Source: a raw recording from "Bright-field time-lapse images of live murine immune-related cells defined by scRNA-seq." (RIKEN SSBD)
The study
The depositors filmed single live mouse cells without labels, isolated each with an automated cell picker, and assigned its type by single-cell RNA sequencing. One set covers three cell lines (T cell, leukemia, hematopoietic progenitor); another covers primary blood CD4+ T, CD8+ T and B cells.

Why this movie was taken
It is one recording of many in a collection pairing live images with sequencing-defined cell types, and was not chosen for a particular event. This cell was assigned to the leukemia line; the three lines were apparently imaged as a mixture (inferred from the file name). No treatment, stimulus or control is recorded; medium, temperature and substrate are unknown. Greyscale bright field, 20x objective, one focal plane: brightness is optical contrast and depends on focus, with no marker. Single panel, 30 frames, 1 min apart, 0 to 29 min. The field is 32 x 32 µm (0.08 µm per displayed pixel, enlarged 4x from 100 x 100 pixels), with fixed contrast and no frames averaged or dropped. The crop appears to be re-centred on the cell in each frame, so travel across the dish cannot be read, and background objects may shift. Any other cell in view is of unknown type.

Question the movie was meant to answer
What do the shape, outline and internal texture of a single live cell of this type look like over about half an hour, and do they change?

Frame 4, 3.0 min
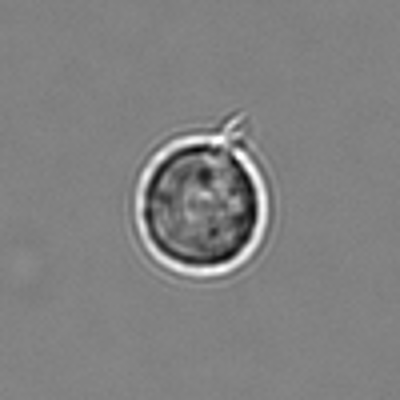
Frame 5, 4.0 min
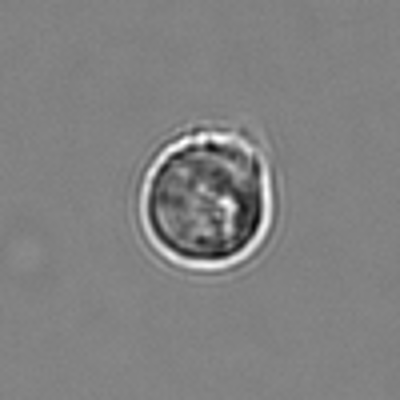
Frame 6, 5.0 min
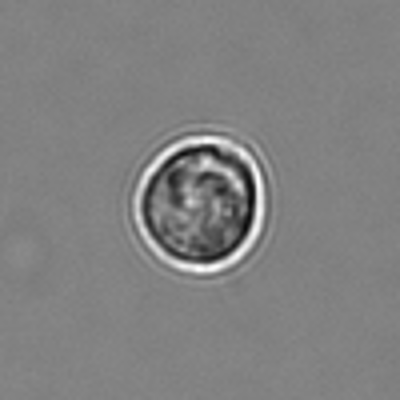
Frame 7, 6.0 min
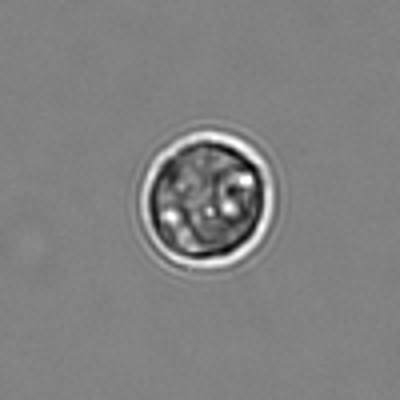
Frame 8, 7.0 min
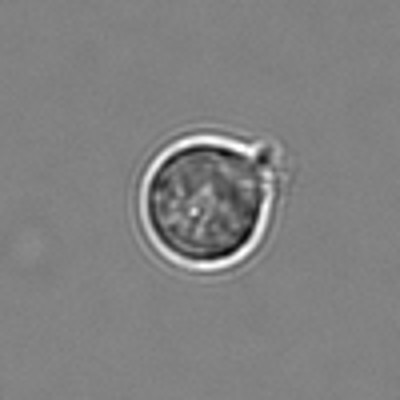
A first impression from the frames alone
Successive surface disturbances seem to step around the rim mostly in one rotational sense (clockwise as displayed). Seen: I ordered the sites by eye, with angles approximate. Three runs appear. From 3 to 10 min, sites go from the upper margin (3-5 min) to the upper-right knob and beaded rim (7 min), the broken right rim (8 min) and the right-hand spike (10 min). A lower veil (12 min) and a left tuft (13 min) may continue this run. From 14 to 21 min, a lower-right streak is followed by a notch, a bottom ruffle, a lower-left spike and veil, and last traces slightly further round. From 23 to 25 min, a right-hand dot is followed by an oblique spike and a lower-right bead. Steps within runs are often roughly 20-40 degrees per minute. Exceptions are the nick at 9 min, the streak at 11 min, the jump at 26 min and the opposite step from 28 to 29 min. The notes treated these as wandering or separate bursts and did not test for a shared direction. Established knowledge: protrusions that circulate around rounded cells ('circus movements') and lateral actin waves are described in other cells. Inference: this cell may carry a circulating cortical wave that dies and restarts. The sites were linked after the fact at 1 min sampling, so aliasing and chance are serious alternatives.

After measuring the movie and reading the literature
Circling edge bumps: no wave shown
On one rounded mouse leukemia cell, small spikes and ruffles came and went in two parts of the edge, and 7 of 9 short moves between them were clockwise, too few and too fragile a count to show that a wave travels around the cell.

One cell was tested, and two decisive tests could not be run: no second comparable rounded cell was found in 5 opened movies, and at one frame per minute lateral continuity cannot be seen.

The cell rounds up within about three minutes and then repeatedly puts out small spikes, knobs and veils. These are seen, and on an unwrapped rim the strong ones stand far above background.

The claim was that they step around the rim in one sense. Taking the strongest site per frame by program, 7 of 9 local steps are clockwise at 3-25 min and 7 of 10 to the end. A plain count gives p=0.18 and 0.34. Shuffling angles gives 0.018 for the sign count but 0.15 for the summed angle. Kymograph asymmetry is more favourable, with two-sided p from 0.027 to 0.13 across windows and thresholds, and sign-flips give 0.035 to 0.27. Several of these go against my reading and favour a bias; however, window and direction were picked from this movie. A simulated site moving at 20-40 degrees per minute would be detected in at least 90% of trials.

The runs are also less orderly than described: run 1 goes back 52 degrees at 9 min, two ruffles coexist at 17 min, and run 3 rests on one measured step of 10 degrees. Of 19 sites, 11 lie in one sector and 7 in another, with one elsewhere. That clustering exceeds uniform placement (p=0.01), though neighbouring frames are not independent.

Could the cell itself turn? Interior texture is trackable in 9 of 29 one-minute steps, 6 clockwise and 2 counter-clockwise. Its direction is not significant (p=0.29). Compensating for the 7 reliable rotations within 3-25 min halves the rim asymmetry, but a control with rotations shuffled among the same steps does as well 19-39% of the time; placed at random steps, 3-12%. Turning is thus a possible contributor, not a proven explanation. Two large rim steps, at 7-8 and 9-10 min, exceed it.

Processing is an unlikely whole cause: grey level and fitted radius are steady and the background spot stays at the left. The single focal plane can hide events and re-centring removes travel.

The record is silent and no source paper was found. Protrusions travelling along cell perimeters are known in adherent cells (PMC3914813).

Conclusion (inference): recurrent local protrusions in two rim sectors of one cell, linked after the fact. A circulating wave is not shown; a slow jittery one, or one near or above 80 degrees per minute, is not excluded. Actin and mechanism are untested.

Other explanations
1. Circulating cortical wave or circus movement, about 10%. For: 7 of 9 local clockwise steps; kymograph p 0.027-0.05 in several settings. Against: backward steps, simultaneous sites, and a simulated 20-40 deg/min wave is found in at least 90% of trials. A very slow, jittery wave (10 deg/min, 40% power) or one near or above 80 deg/min is not excluded.
2. Slow clockwise turning carrying long-lived sites, about 20% as the main cause of the apparent order. For: 9 of 29 steps trackable, more than chance; reliable interior vs rim steps at 4, 18, 20, 23 min are +12/+18, +4/+16, +8/+14, +16/+10. Against: turning direction 6 vs 2 is itself p=0.29; shuffled rotations reduce the asymmetry nearly as well in 19-39% of shuffles for the reliable set; large steps at 7-8 and 9-10 min unexplained; little tracking before 16 min.
3. Crop, circle-fit, focus or display artefact as the whole cause, under 5%. Grey level and corner noise are stable, fitted radius 61-64 px after 2 min, background spot stays at the left. Frames were not averaged or dropped; single-plane projection can hide events above or below focus and re-centring removes travel, which could shift apparent angles slightly.

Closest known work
PMC3914813 (opened, passages) is nearest: it reports protrusions travelling along the cell perimeter and cites lateral waves around spreading cells. Same: sites moving along the edge. Differs: adherent lamellipodial cells, and mainly a model. Left as new: nothing established; only the untested possibility in a rounded leukemia cell.
PMC5762918 (opened, Methods passage only; abstract): stimulation-dependent travelling cortical waves in immune cells (RBL-2H3 tumor mast cells); differs in stimulus and protein readout.
PMC7616836 (opened, passages): actin waves that stall to form macropinocytic cups; similar ruffles are possible here, no circulation around a rounded cell in the passages read.
PMC3989058 (opened) and PMC9337749 (opened): bleb reviews; no match for circus movement.
PMC10276800, PMC7929972, PMC3278835 (not opened): wave models or edge dynamics.
Circus movements are known from memory; checks returned no paper on them.

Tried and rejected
Within-frame angular-median kymograph: noisy, fails on elongated cells; replaced. First interior rotation estimate: large unreliable angles; repeated with centre search, empirical null and a known-rotation control. Granule tracking: ambiguous; the left granule reads 294, 301, 294, 310, 312 deg at 21-25 min, not steady. The claim in my first draft that turning explains the bias was narrowed after the shuffled-rotation control; its larger correction set was also hand-selected. Other movies' rotation bias: dropped, no comparable cell.

